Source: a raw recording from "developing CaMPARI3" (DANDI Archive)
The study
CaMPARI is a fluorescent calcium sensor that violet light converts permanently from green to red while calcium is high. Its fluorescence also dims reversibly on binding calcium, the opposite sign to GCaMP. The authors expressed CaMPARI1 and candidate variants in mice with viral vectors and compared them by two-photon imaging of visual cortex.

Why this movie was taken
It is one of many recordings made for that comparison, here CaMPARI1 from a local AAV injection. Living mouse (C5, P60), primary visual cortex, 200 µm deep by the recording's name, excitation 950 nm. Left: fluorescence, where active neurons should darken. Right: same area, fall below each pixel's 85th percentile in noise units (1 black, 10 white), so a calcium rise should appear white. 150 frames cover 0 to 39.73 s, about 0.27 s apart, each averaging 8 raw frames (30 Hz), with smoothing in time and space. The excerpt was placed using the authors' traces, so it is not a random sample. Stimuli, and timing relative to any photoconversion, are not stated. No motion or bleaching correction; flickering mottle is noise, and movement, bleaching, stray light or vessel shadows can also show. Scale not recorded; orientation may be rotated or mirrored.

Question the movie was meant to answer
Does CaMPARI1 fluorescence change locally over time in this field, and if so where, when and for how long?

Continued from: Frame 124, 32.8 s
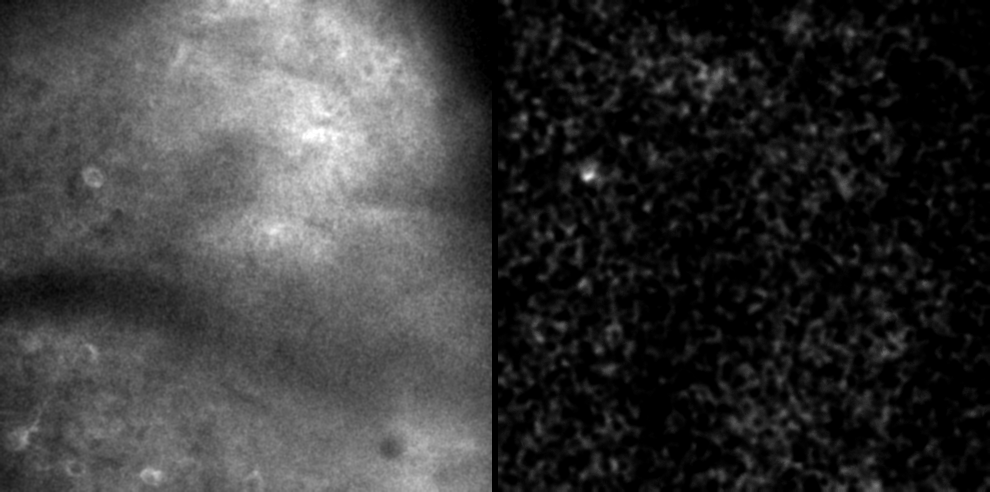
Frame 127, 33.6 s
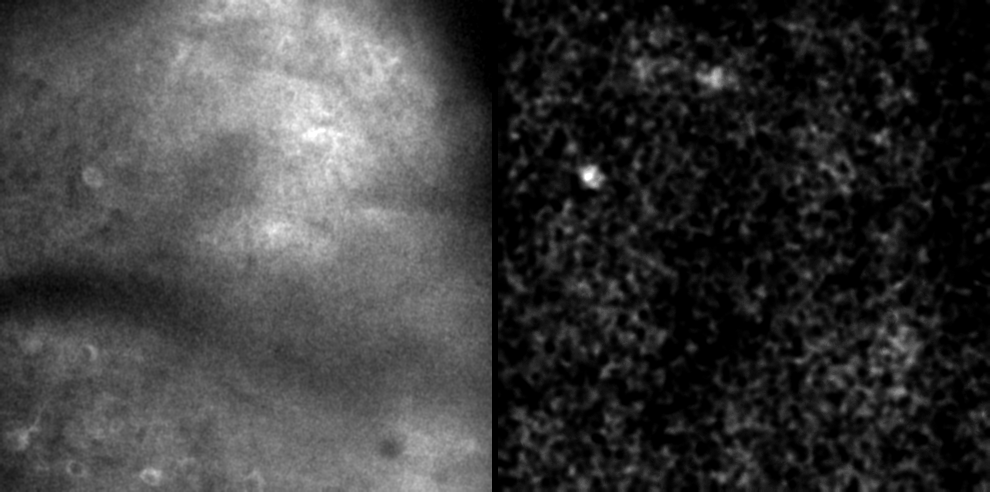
The isolated neuron keeps dimming, as expected if spikes are still loading calcium faster than pumps clear it. Its deficit deepens from about 11% to 15% and covers most of the soma by 33.6 s, about 1.6 s after onset. The edge neuron dips by about 5%, no more than the tissue around it, so calcium entry in the isolated cell alone remains plausible. Its ring is fainter against the nucleus, which cytoplasmic dimming would itself produce.

The neuropil beside the vessel-like spot, toward the tissue centre, regains its deficit from about 33.1 s, and the core of the vessel shadow darkens with it. Recurrence of both together again fits blood absorbing light overhead at least as well as shared activity.

In the strongly expressing zone, a compact spot emerges from weak mottle and stands out by 33.3 s, about the size of a cell body and dimming in time with the isolated neuron. It has no clear soma outline and is only at the upper end of the noise, so local calcium is possible but not established.

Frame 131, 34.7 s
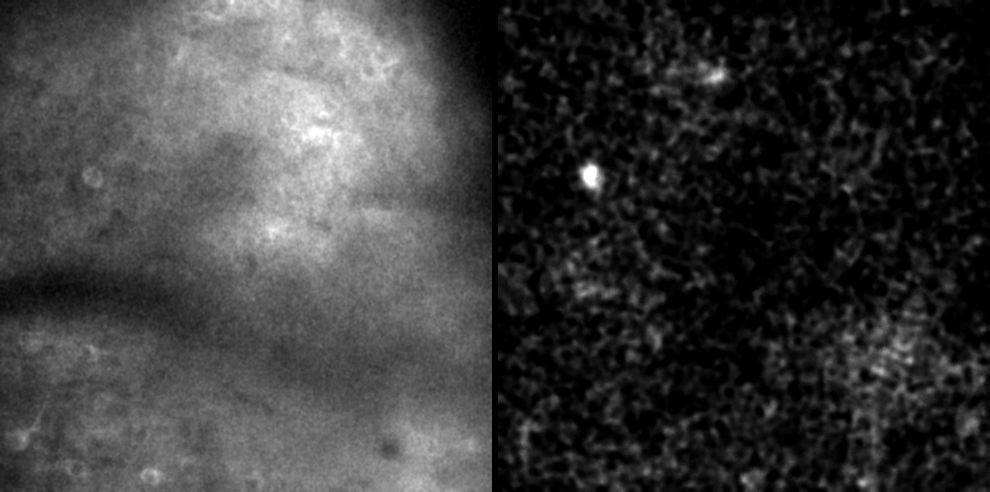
The isolated neuron reaches its deepest dimming so far, as expected if continued spiking keeps calcium entry ahead of clearance. Its deficit deepens to about 19% at 34.4 s, covers most of the soma and then holds near 18% through 34.7 s, more than 2 s after onset. The edge neuron is only about 5% down, like the tissue around it. The isolated cell's thin ring and dark nucleus are visible at 34.7 s while its deficit remains deep, so refocusing that fills in the nucleus cannot be the whole explanation. This is the strongest case yet for somatic calcium.

Other cells dim weakly at the same time, among them the ring-like cell beyond the vessel shadow and the edge neuron's neighbour, by about 6 to 7%. That is only slightly more than their surroundings, and could be weaker activity or shared light loss.

The neuropil beside the vessel-like spot dims more broadly and densely, in its recurrent location and together with the vessel shadow, which favours blood absorption at least as much as shared activity. The compact spot in the strongly expressing zone persists at full strength, still without a soma outline.

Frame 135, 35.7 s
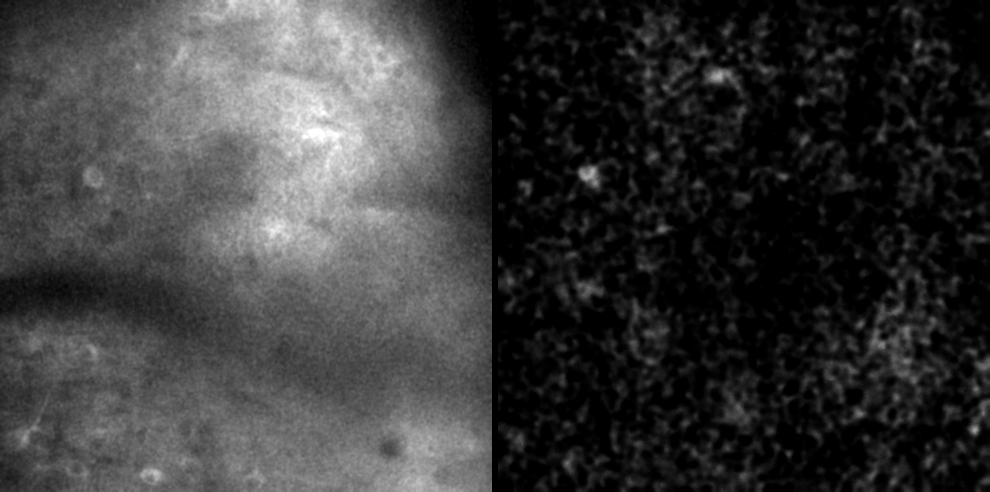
The isolated neuron begins to recover, as expected if its firing slows and pumps and exchangers get ahead of calcium entry. Its deficit stays deep until about 34.9 s, then weakens steadily, but about 11% remains at 35.7 s, more than half of the peak and nearly 4 s after onset. The rise, short hold and gradual fall suit a somatic calcium event, and the edge neuron shows no event of its own.

The neuropil beside the vessel-like spot is only starting to brighten. Its dense core thins after about 35.2 s, yet the patch is still more than 5% down at 35.7 s, while the vessel shadow's core recovers somewhat sooner. Calcium clearance and falling blood absorption would both give this.

The compact spot in the strongly expressing zone weakens only slightly and is now about 3 s old. It thus follows the isolated neuron with a small delay, still without a soma outline.

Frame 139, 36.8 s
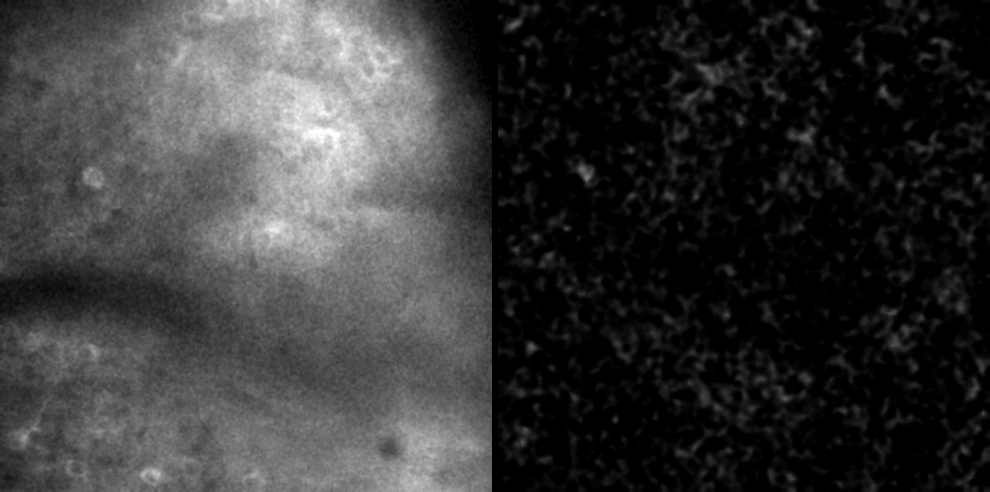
The isolated neuron keeps recovering, quickly and then slowly, as expected if firing has slowed and calcium is being cleared. Its deficit falls from about 11% to 8% between 35.7 and 36.3 s and then levels off near 7% at 36.8 s, almost 5 s after onset, visible as a faint remnant over part of the soma. The fast fall followed by a slower tail suits calcium leaving CaMPARI1. The edge neuron is close to its bright level.

The surrounding tissue brightens at the same time, so part of this phase is shared. The neuropil patch beside the vessel-like spot thins mostly between 35.7 and 36.3 s, leaving small scattered remnants, and the vessel shadow brightens too.

The compact spot in the strongly expressing zone fades after 36.0 s into a weak, diffuse remnant at 36.8 s. It has lasted about 4 s in parallel with the isolated neuron, but without a soma outline and with this shared brightening, local calcium remains unproven.

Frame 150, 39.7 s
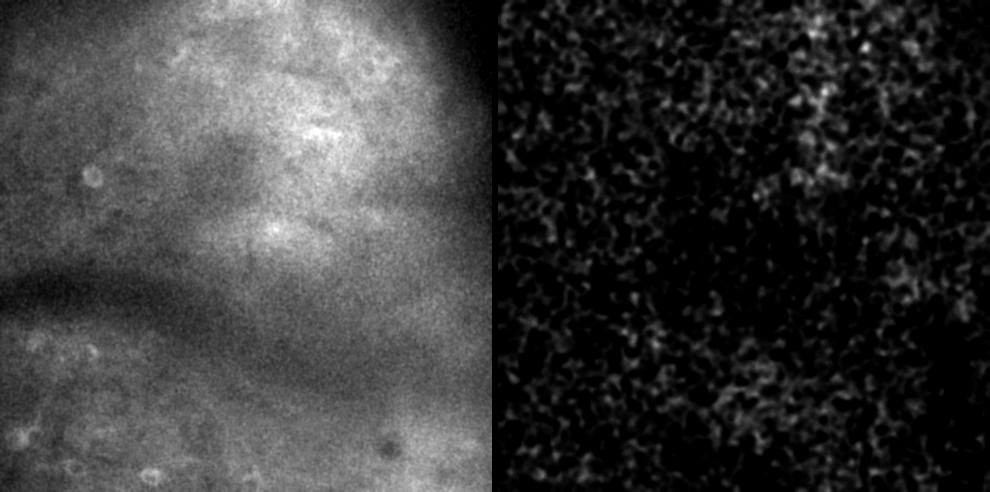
The isolated neuron's deficit sinks into the background without quite returning to its brightest level: about 7% at 37.3 s, barely visible at 37.9 s and merged with the surroundings by 38.4 s, at about 4%. The clear part of its dimming therefore lasted about 6 s, with a slow tail as expected when residual calcium is cleared and leaves CaMPARI1. The edge neuron is bright.

The neuropil moves the opposite way, dimming weakly from about 37.9 s in the strongly expressing zone and in tissue short of the vessel-like spot, while the patch beside that spot stays bright. The isolated neuron dips slightly again with this change, to about 6%. These broad, outline-free changes are only a few percent and could be shared light or blood-volume change as easily as network activity. The streak that sharpens at 39.7 s is partly noise, since less averaging at the end of the excerpt makes everything grainier.

Overall, the isolated neuron's dimming from about 32 s is the best local calcium candidate, and the joint dimming of the isolated and edge neurons from about 19 s is the next best; neuropil calcium is unproven.

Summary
Spiking opens calcium channels in visual cortex neurons. The calcium binds CaMPARI1 and reversibly dims it until pumps and exchangers clear the ion. Here the sensor fills neuropil and a few ring-shaped cell bodies with dark nuclei.

Two somata give the clearest local signals. The isolated neuron starts about 11% dim and recovers by about 5 s, dims by 6 to 8% from about 8 s without fully recovering, then by 14% from about 19 to 27 s and by 19% from about 32 to 38 s. The neuron near the field edge dims by 9% from about 8.5 to 13 s and by 14% from about 19 to 26 s, but at 34 s only as much as its surroundings. A third, ring-like cell beyond the vessel shadow falls by about 10% near 22 s. These changes reverse, unlike photoconversion or steady bleaching. The cells do not shift sideways measurably and no neighbour brightens in exchange, so movement is a poor explanation, though a small depth change is not excluded.

Most tissue changes by only a few percent. Neuropil beside the small vessel-like spot is dim at the start, bright at 6 to 7 s, and dim again at about 9.6 to 12.5, 14.7 to 16, 22 to 24.3 and 33.1 to 35.7 s. The vessel shadow's core darkens with it almost exactly, without widening or sliding. Absorption by overlying blood is therefore the likelier cause.

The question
Mostly answered. Fluorescence changes locally, most clearly in two cell bodies; calcium is the probable but unproven cause. The best event is the isolated neuron's: onset about 32 s, deepest near 34.4 s, lost in the background by 38.4 s. At 33.6 s it stands out while the edge neuron is no dimmer than its surroundings, and at 39.7 s it no longer stands apart. The 22.9 s frame shows both neurons 13% down, in episodes lasting about 7 to 8 s. A median peak dimming of about 10% was reported for visually driven V1 neurons with this sensor [PMC9871923], so the sizes are plausible. Neuropil changes, including the patch at 0 and 14.7 s, and compact spots without soma outlines do not establish local calcium.

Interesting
1. Somatic dimming tends to recur every 11 to 13 s, with onsets near 8, 19 and 32 s. In three other CaMPARI1 recordings from two other mice of this dataset, many of the strongest dimming sites also recur about every 12 s, at nearly the same phase counted from the start of recording. A repeated visual stimulus is my guess: published work with this sensor used 4 s of gratings followed by 4 or 8 s of grey [PMC9871923], but no stimulus timing is stored here, only about three cycles fit in the clip, and a shallower recording of this mouse lacks the rhythm. The stimulus log would test it.

2. The clear somatic dimming lasts about 4 to 8 s, sometimes with a plateau. This could mean prolonged firing, or slow calcium release: CaMPARI1 unbinds calcium more slowly than CaMPARI2 [PMC6202339]. I am fairly sure of the duration, but not of its cause. Cell-attached recording during imaging would relate spikes to dimming and recovery.

3. The neuropil patch and the vessel shadow dim together, in two places along one vessel's path. In mouse V1, calcium-insensitive GFP also varies as overlying vessels change the light reaching and leaving the tissue [PMC12119086]. The coupling is clear, the vascular cause is a guess, and activity could drive the blood change. Labelling plasma and adding a calcium-insensitive marker would test it.

